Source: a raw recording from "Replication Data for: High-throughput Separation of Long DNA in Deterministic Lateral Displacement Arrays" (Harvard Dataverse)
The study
The authors drive stained, purified DNA of different lengths by pressure through PDMS micropillar arrays designed to sort by size, varying DNA length, concentration and flow speed. There are no cells; this is passive polymer transport.

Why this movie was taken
It is one of a series recording where DNA leaves the array at different pressures and concentrations. Here the sample is phage lambda DNA (48.5 kbp), 6 µg/mL, in 5x TE with 3% beta-mercaptoethanol plus Pluronic, at 2000 mbar (mean speed in the gaps about 17000 µm/s). The view is the array outlet; flow runs bottom to top (inferred). The sample was fed in along one side, next to DNA-free buffer. Grey is widefield fluorescence of DNA stained with a YOYO dye; pillars are unstained. Pillar pitch is about 18 µm, gaps 2.8 µm, row shift 1/50. 10x, 1.6 µm/pixel; 197 frames, 101.7 ms apart, about 20 s, the whole recording. Exposure is 100 ms, so moving DNA is motion-blurred, single molecules are not followed, and apparent pattern motion can be aliased. When flow started is unknown. Contrast is fixed (gamma 0.7); brightness is not comparable between movies.

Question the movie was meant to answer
How is the DNA distributed across the array width at the outlet at this pressure and concentration, and does that change during the recording?

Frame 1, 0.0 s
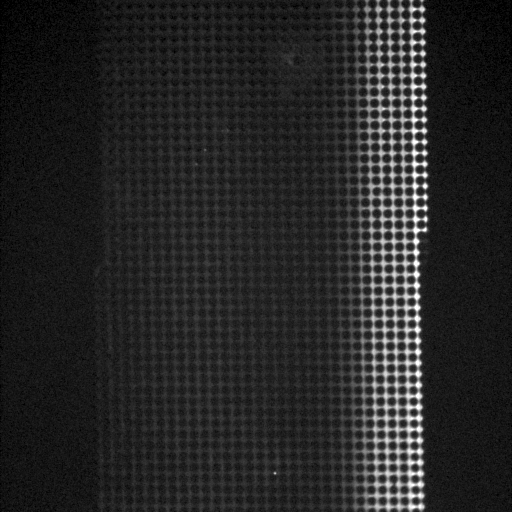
The system is a stream of lambda DNA, each molecule a flexible 48.5 kbp coil, probably one to two micrometres across at rest, pushed through an array of unstained pillars. Each row is offset by 1/50 of the pitch. In such arrays, small particles zigzag with the mean flow, while coils above a critical size are bumped at each pillar and carried along the tilt. The usual empirical formula [PMC7770818] puts that size near 0.6 µm for these gaps, so resting coils should exceed it, but fast shear can stretch them. At 6 µg/mL the DNA is probably dilute: published values imply an overlap concentration near 100 µg/mL for lambda DNA in similar buffer [PMC10893274].

At the start, the DNA is already concentrated along one side wall: YOYO fluorescence fills roughly the last six lanes, brightest in the outer two, then falls over two or three lanes to a faint level across the other four-fifths. That residue may be fragments, free dye or background. The band runs evenly along the flow, although DNA crosses the field in about one or two exposures, so fine structure would be smeared. Isolated fixed points are probably adsorbed DNA.

The pillar columns lean away from that wall along the inferred flow, so bumping should carry DNA away from it. Pile-up there therefore suggests DNA fed along this wall and barely displaced. Slower recordings fit: the densest lane lies about 14 lanes from this wall at 20 mbar and about six at 500 mbar.

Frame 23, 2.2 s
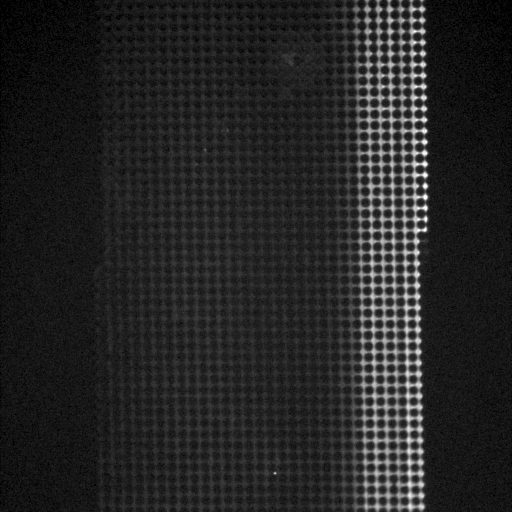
The array keeps delivering lambda DNA in the same narrow stream along one wall, but the way the molecules share the lanes within that stream is not steady. At about 0.7 s the YOYO signal is concentrated in the two or three lanes nearest the wall; by now it is flatter and dimmer at the wall, spread more evenly over about six lanes, with a sharper inner edge. The whole stream also holds about 14% less DNA signal than at 0.7 s. These shifts go back and forth within a few tenths of a second, so they look like fluctuation, not a trend.

Each shift spans the length of the field. DNA crosses the view in roughly one exposure, so successive frames sample mostly new molecules and the variation probably starts upstream, perhaps from uneven supply or from coils being displaced by differing amounts. The faint signal elsewhere stays level, but at 1.6 and 2.0 s isolated bright molecules show there as a short dash across a slot between successive pillars, with a trail of spots in the lane upstream. At 2.0 s the trail continues in the next lane toward the wall. That is how a molecule stepping between lanes should look, with the mean flow and against the tilt, as zigzag transport predicts. The brightest isolated point stays put under this flow, which supports adsorption.

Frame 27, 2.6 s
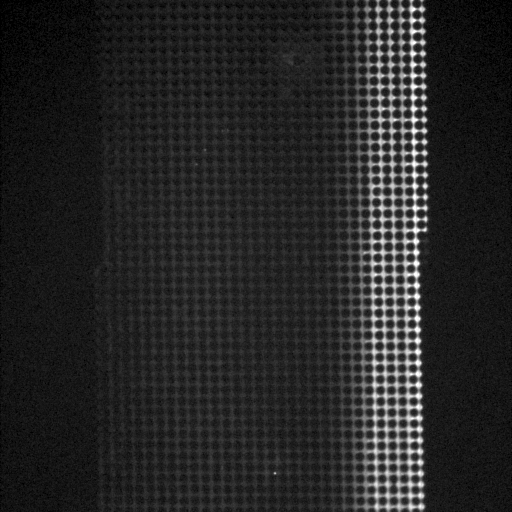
Over these 0.4 s the stream gains lambda DNA almost everywhere. The YOYO signal rises in each of the five lanes nearest the wall, and the stream's total grows by nearly a fifth. Only the innermost bright lane loses, so the sharp inner edge softens into a graded fringe and the bright core ends about one lane closer to the wall.

Gains in nearly every lane point mainly to more DNA arriving, as fluctuating supply from upstream would give; the loss at the inner margin shows some sideways change as well. The gain builds in the same direction across successive exposures, each sampling mostly fresh molecules, so something upstream seems to vary over several transit times, though aliasing could hide faster swings. An unsteady feed would fit, and so would flow made unsteady by stretched DNA, but nothing here separates them. The faint signal across the rest of the array stays level, so the stream remains confined.

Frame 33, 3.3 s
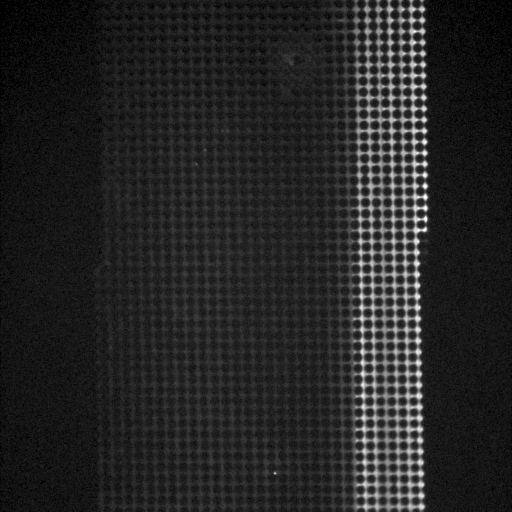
The lambda DNA stream switches from a wall-heavy, graded distribution to a broad plateau with an abrupt inner edge. Until about 3.1 s the YOYO signal stays highest in the lanes near the wall and tails off gradually inward. By 3.3 s it is shared over about six lanes, with a shallow dip in the fourth and a slightly raised sixth, and then drops by about half in a single lane.

The wall and mid-stream lanes dim while the sixth lane gains strongly and the seventh slightly, so DNA shifts toward the inner margin of the stream. The total falls by about an eighth as well, so supply probably varies along with the sideways sharing. A whole-stream shift would not leave the dip and raised margin; varying displacement upstream remains possible.

At 3.2 s the inner edge is sharper in the upstream half, then spans the field one exposure later. This supports the inferred flow direction and suggests that the pattern takes about one exposure to cross, plausible because DNA slows between the narrow gaps. The rest of the array remains faint.

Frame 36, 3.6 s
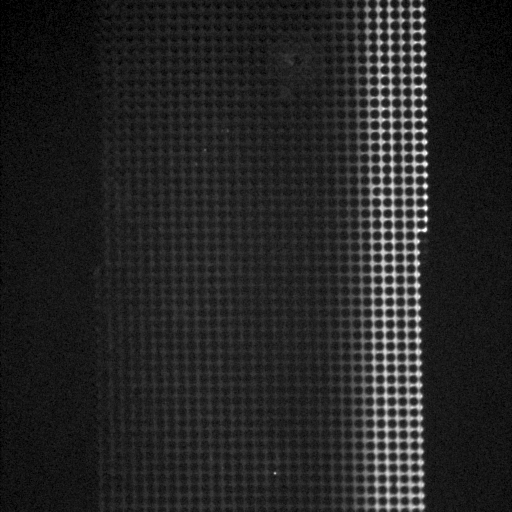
The lambda DNA does not hold the plateau: within one exposure the abrupt inner edge softens, and by 3.6 s the stream is again a narrower bright core with a graded fringe. The innermost bright lane loses more than half of its YOYO signal above background, while lanes in the middle of the stream gain. The lanes beyond the former edge also lose a little, so the fringe is what remains in the drained lane and not DNA spreading outward.

The total changes by only a few per cent, so the mid-stream gain suggests real sideways redistribution toward the core. Simple blurring of a swinging edge would have put DNA beyond it and would not brighten the core.

This is the second passage from plateau to graded profile, about 1.1 s after the first, so the stream seems to revisit similar states. Two passages do not establish a rhythm, and the exposure rate could alias a faster one. Fluctuating displacement upstream, possibly from unstable flow of stretched DNA, remains a guess. The rest of the array stays faint.

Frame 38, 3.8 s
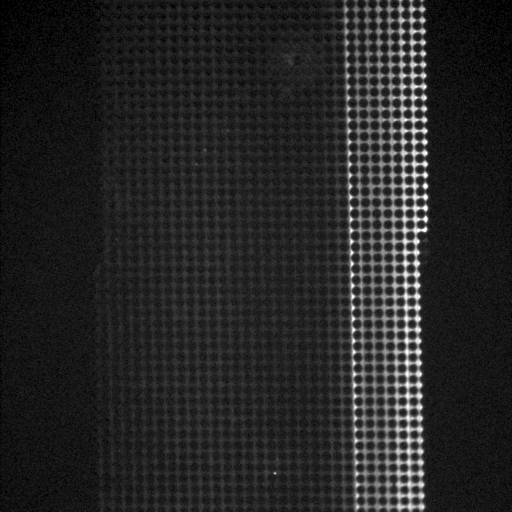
The lambda DNA switches back to a sharp-edged stream, now depleted in the middle. At 3.6 s the YOYO signal fades gradually inward; at 3.7 s the upstream half has an abrupt inner edge, and by 3.8 s the edge spans the field, in the seventh lane and so one lane farther from the wall than the plateau at 3.3 s. That innermost lane and the two or three nearest the wall have brightened while mid-stream lanes have dimmed. A swinging, flat stream could not produce a bright rim, so DNA is probably being redistributed sideways upstream; the total also rises by nearly a tenth, so supply may vary too.

This is the second sharp edge to arrive upstream first, about 0.5 s after the last, supporting the inferred flow and a crossing time near one exposure.

The edge follows a single leaning lane between pillar columns for the whole field. Bumped DNA would do this, but undisplaced DNA can also keep one lane for up to 50 rows, slightly more than the view holds, so the edge does not show which mode the DNA is in. The rest stays faint.

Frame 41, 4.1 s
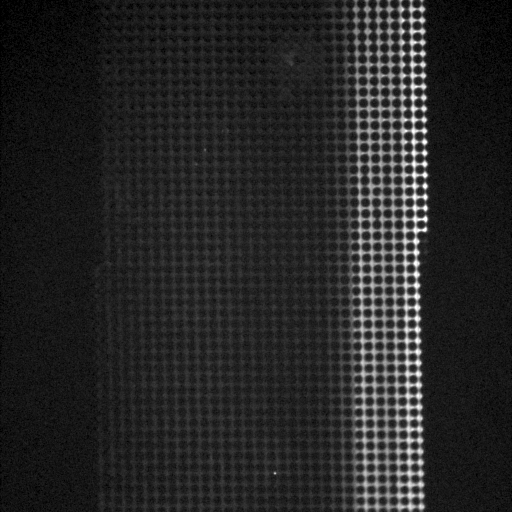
The lambda DNA loses its bright inner rim within one exposure, briefly begins to regain it, then settles into a more even stream. At 3.9 s the innermost lane dims, mid-stream lanes fill in and a graded fringe appears, so depletion of the middle reverses along with the rim, again suggesting sideways redistribution of the coils. At 4.0 s the sharp edge returns, but only in the upstream half. By 4.1 s it has softened there too, leaving a fairly even core about one lane narrower than at 3.8 s, with a weak fringe.

This is the third sharp edge seen upstream first, but the first that never spans the field. It probably lasted less than an exposure and was averaged away downstream, though row-by-row camera readout could mimic an upstream-first order. Changes this brief approach the sampling limit, so no rhythm can be inferred; their upstream cause, possibly unstable polymer flow, remains unresolved. The rest stays faint.

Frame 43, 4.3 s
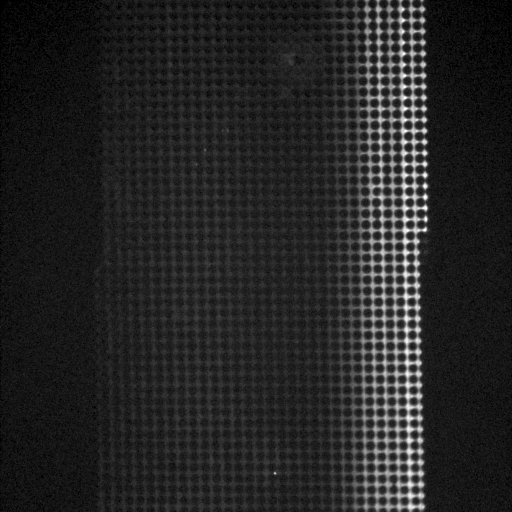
The lambda DNA stream loses its even core and becomes graded again, with its densest part now one lane in from the wall. By 4.2 s the innermost bright lane has dimmed and leaves a fringe, while the core is still fairly flat. By 4.3 s the YOYO signal forms a ridge in the second lane and falls off inward, and the wall lane is weaker than that ridge.

DNA drains from the inner margin without spreading outward: the lanes beyond it lose signal too. Only the ridge lane and a mid-stream lane gain slightly and the total falls by about a tenth, so less DNA is arriving at the stream's inner side, with at most part of the loss moved toward the core. The cause is unresolved.

At 4.2 s a single molecule or aggregate draws a faint dotted streak along one lane in the DNA-poor part, from the inlet end through most of the field; at 4.3 s the same lane shows only the last stretch toward the outlet. It therefore covers at least 0.66 mm in one exposure, about 6.6 mm/s or more, which confirms the flow direction. It is brighter at the wide crossings, where the flow slows, and keeps its lane over some 45 rows. The rest stays faint.

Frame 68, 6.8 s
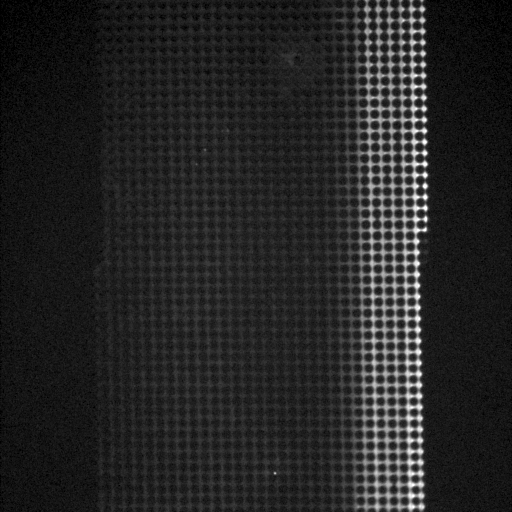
The lambda DNA keeps cycling between the same kinds of distribution without drifting toward a new one. Over these 2.5 s the stream is first wall-weighted, flattens near 5.2 s, is graded again near 5.4 to 5.5 s, flattens once more near 5.8 s, and gathers into a strong ridge one lane in from the wall at 6.2 s. By 6.6 s the fifth lane rivals the wall lanes, and at 6.8 s the core spans about six lanes with a steeper inner edge. The faint signal elsewhere stays level, so the fluctuation is confined to the stream.

The densest lane moves between the outermost two and then largely evens out, which argues against a fixed clog or adsorbed DNA setting the pattern. Variable supply or sideways transport upstream still fits.

A new wall lane opens where the array boundary steps outward, and within two or three rows it carries about two-thirds of its neighbour's signal, in every exposure. Some coils must cross from the neighbouring lane against the tilt. Flow entering the new lane would carry undisplaced DNA with it, so this fits weak displacement, although the boundary may also disturb the flow locally.

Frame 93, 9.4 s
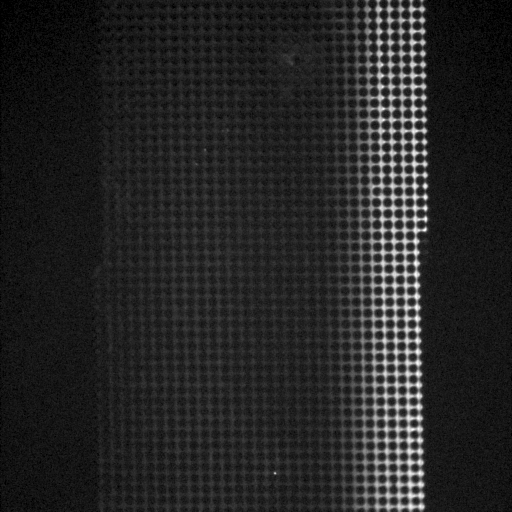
The lambda DNA keeps reshuffling within its stream and returns to a fairly even distribution, now with a narrower core. Just after 6.8 s, at 6.9 s, a bright inner rim appears in the seventh lane, sharp in the upstream half only, so the sharp-edged state recurs and passes within about an exposure. YOYO signal becomes weighted toward the wall by 7.5 s, spreads out again near 7.8 s, then gathers into a strong ridge one lane in from the wall at 8.8 to 9.0 s. By 9.4 s that ridge has levelled into about four or five bright lanes, with a fringe two or three lanes wide. Compared with 6.8 s, the inner lanes have lost DNA while mid-stream lanes have gained and the total is nearly unchanged, so here the coils are redistributed rather than simply supplied in smaller numbers.

At 8.2 and 8.8 s isolated molecules in the DNA-poor lanes are caught as a dash across a slot between successive pillars, joining a trail in one lane upstream to the next lane toward the wall downstream. This is a lane crossing with the mean flow, as expected for zigzagging, undisplaced molecules. The faint signal across the rest of the array is otherwise level, with no sign that the fluctuations spread the stream beyond its fringe.

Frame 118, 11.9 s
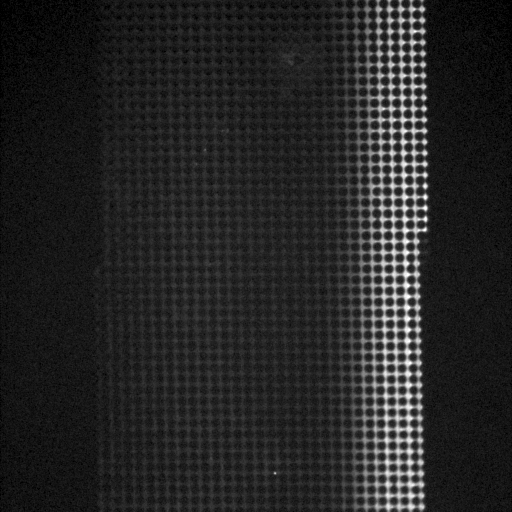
The lambda DNA is still being reshuffled within its stream, with no sign of settling more than halfway through the recording. From the even core at 9.4 s, YOYO signal becomes weighted toward the wall by 9.8 s, then gathers in the middle of a narrower core near 10.3 s. At 10.6 s the wall lane and a mid-stream lane are both bright with a dimmer lane between them. The stream widens to about six lanes at 11.5 s, with a steeper though not abrupt inner edge. By 11.9 s it is graded again, with a ridge over the second to fourth lanes beside a weakened wall lane.

The two separate maxima are hard to explain by shifting or blurring one uniform stream, so they strengthen the case for uneven sideways structure set upstream. Unsteady feeding or unstable flow of stretched coils could produce it. The broad profile and near-wall ridge both recur from earlier, suggesting sustained fluctuation rather than start-up relaxation, although this sampling cannot give a rhythm. The faint signal elsewhere stays level.

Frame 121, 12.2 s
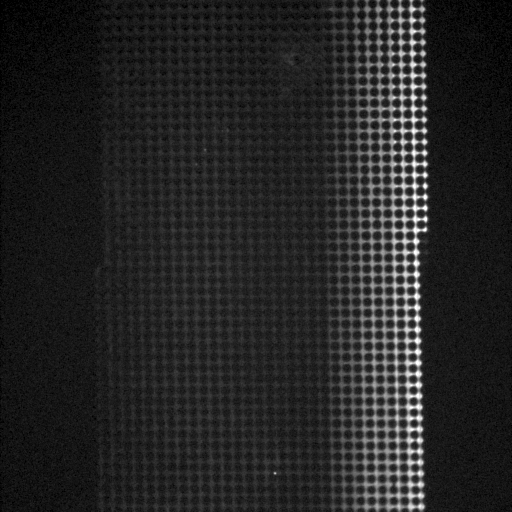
The lambda DNA spreads out of its dense core in both directions, gaining at the wall while also reaching farther inward. At 11.9 s the YOYO signal peaks just in from a weaker wall lane. Over the next exposures the wall lane brightens and the second to fourth lanes dim, and by 12.2 s the wall lane matches or exceeds its neighbour. The inner fringe now extends roughly two lanes farther, making the stream eight or nine lanes wide, and ends in a faint but fairly distinct step.

Gains on both flanks with loss between them argue against a simple change in supply or a shift of the whole stream, although the total also falls by several per cent, so less DNA is arriving too. The step could mark the farthest reach of a stream that widens and narrows within one exposure, so the gradient may be a time average rather than a steady sorting of coils by lane. What drives it upstream remains unresolved. Beyond the step, the faint signal is unchanged.

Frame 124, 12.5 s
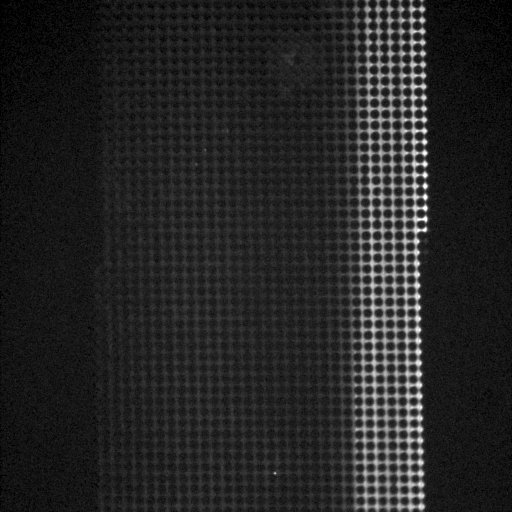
The lambda DNA gathers back from both flanks into a compact, fairly even core, reversing the spread of the previous note. Over three exposures the wide inner fringe drains, its faint outer step disappears and the wall lanes dim, while the fifth and sixth lanes gain YOYO signal. By 12.5 s about six lanes are similarly bright, with a shallow dip in mid-stream and a slight excess at the wall.

The total is unchanged, so loss on both sides with gain between them points to sideways redistribution here. The vanished step shows that the stream's outer reach moves, so it is not a fixed sorting boundary.

By 12.5 s the inner edge is abrupt and a lane fuller in the upstream half but still softer downstream, which fits a pattern carried in by the flow. The upstream driver remains unproven. The rest of the array stays faint.

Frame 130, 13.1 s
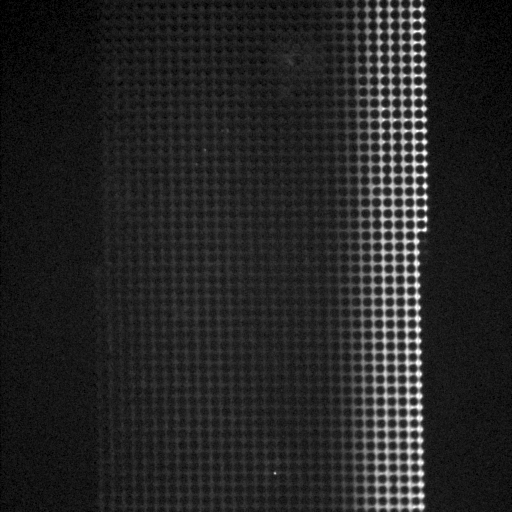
The lambda DNA briefly fills a wider sharp-edged stream, then returns to a graded one that persists to the end of the interval. At 12.6 s a seventh lane is filled along an abrupt inner edge, but only in the upstream half; one exposure later the edge has retreated to the sixth lane along the whole field, while the wall lanes regain YOYO signal. The wide state therefore probably passed within about one exposure. At 12.8 s the innermost bright lane drains and leaves a fringe two or three lanes wide. By 13.1 s there is a compact core of four or five lanes with a modest wall excess. The edge and the interior need not change together. Variable upstream transport still fits; its cause remains unproven.

At 12.6 s only, two short bright dashes lie across the flow in neighbouring lanes of the otherwise DNA-poor part at the upstream end, linked to spots along the lanes. They are probably isolated molecules slowing as they cross from one lane to the next between successive pillars, as zigzagging, undisplaced molecules do. The background there otherwise stays level.

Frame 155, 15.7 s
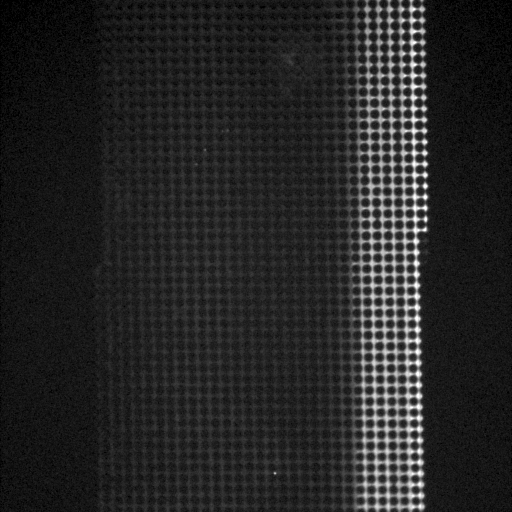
The lambda DNA keeps moving between the same few distributions, ending in another sharp-edged plateau about 3 s after the last one. The compact core at 13.1 s gives way by 13.5 s to a ridge one lane in from the wall, then to a flatter, dimmer stream with a long inner fringe at 13.9 s. At 15.3 s YOYO signal is strongly wall-weighted; by 15.7 s the wall lanes have dimmed and about six lanes are similarly bright with an abrupt inner edge.

The fourth to sixth lanes gain as the wall lanes lose, while the fringe beyond hardly changes, so coils are again probably redistributed sideways upstream. Along that edge, a partly filled seventh lane is clear upstream at 15.6 s and lies farther downstream at 15.7 s, a brief widening being carried past.

At 13.2 s an isolated molecule near the fringe is caught crossing between lanes toward the wall, as expected for undisplaced DNA. Recurrence of the plateau this late argues further against start-up relaxation, though its driver remains a guess. The rest of the array stays faint, so confinement persists.

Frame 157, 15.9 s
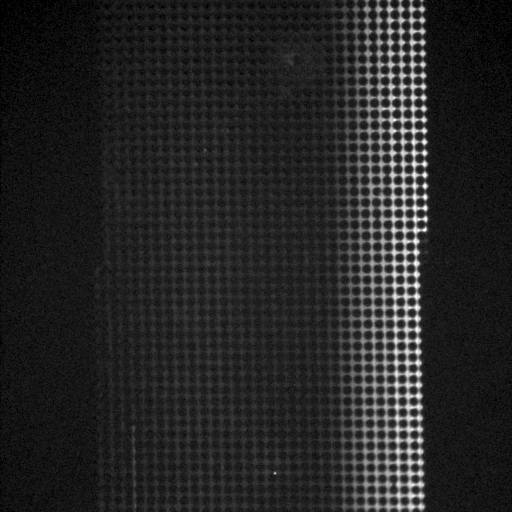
The lambda DNA loses its sharp-edged plateau and becomes a wide gradient across eight or nine lanes, resembling that of 12.2 s. At 15.8 s the inner bright lanes dim and a graded fringe forms, more evident in the upstream half. By 15.9 s the YOYO signal is strongest in the second and third lanes from the wall and falls through the former plateau to a faint inner step. The fourth to sixth lanes lose most; the third and the fringe gain a little and the wall lane does not. The total falls by nearly a tenth, so less DNA is arriving in addition to any sideways redistribution, and blurring of a moving edge could widen the fringe. The driver remains unproven.

Far from the stream, close to the opposite wall, a single bright object, probably an aggregate or a long DNA molecule, enters at the inlet end and draws a straight streak that stops within the field. No matching streak appears elsewhere in that lane one exposure earlier, as departure would require, so this independently supports the inferred flow direction. The streak follows one lane, while the surrounding faint signal stays level.

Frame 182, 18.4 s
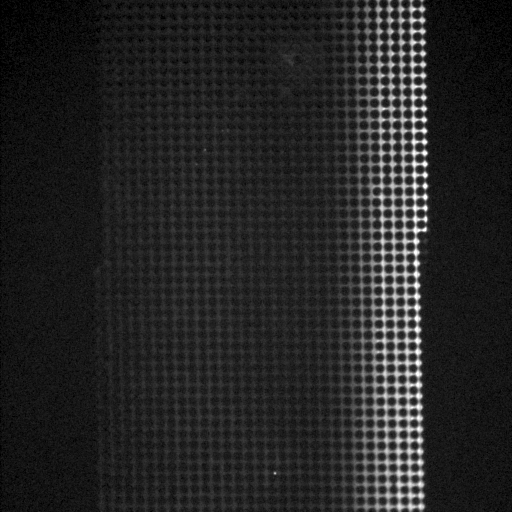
The lambda DNA continues to redistribute within its confined stream, with no sign of settling this late in the recording. From the wide gradient at 15.9 s, it gathers by 16.3 s into a flatter core of about six lanes with a steeper inner edge. At 16.9 s a seventh lane fills along a sharp edge in the upstream half only, and at 17.1 s the DNA concentrates in a mid-stream ridge with weaker lanes toward the wall. By 17.6 s the wall lane dominates and the fringe has widened again. By 18.4 s the wall excess has softened and the fringe has drained, leaving a compact core of four to five lanes. The densest lane moves from mid-stream to the wall side within about 0.4 s, which fits fluctuating transport upstream better than a fixed obstruction.

The bright object that entered near the opposite wall at 15.9 s travels on along the same lane at 16.0 s and leaves at the outlet end by 16.1 s, moving at about 4.4 mm/s. It keeps one lane over some 45 rows, as a bumped particle would, though an undisplaced one could nearly do so.

At 16.3 s a short bright dash lies across the flow in the DNA-poor lanes, joining a trail in one lane upstream to the next lane toward the wall downstream. It is probably a molecule slowing as it crosses between lanes, not one caught on a pillar. The surrounding faint signal stays level.

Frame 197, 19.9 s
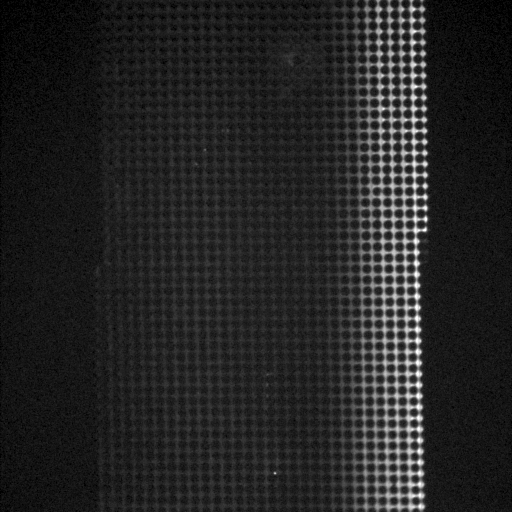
The lambda DNA is still fluctuating when the recording ends, so the outlet never reaches a steady distribution. From the compact core at 18.4 s, the stream becomes more graded toward the wall by 18.5 to 18.6 s, then flattens by 19.1 s. At 19.4 s YOYO signal is concentrated in the three or four lanes nearest the wall; at 19.6 s the fourth and fifth lanes lead instead, and by 19.7 s about five lanes are similarly bright. At 19.9 s the inner edge is soft. Compared with 18.4 s, the five lanes nearest the wall all hold less DNA while the fringe is nearly unchanged, so this net change looks like a drop in supply of several per cent and not a sideways shift.

Over the 20 s, DNA stays in roughly the outer quarter of the array, fluctuating among recurring profiles without a clear drift. That favours sustained unsteady transport or feeding over start-up relaxation or progressive clogging. The stream's inner margin, averaged over time, runs nearly straight along the channel instead of following the leaning lanes, as DNA carried with the mean flow would.

At 19.9 s a dash across the flow with a row of spots upstream of it, in the DNA-poor part, is probably another molecule crossing between lanes; the surrounding signal stays level.

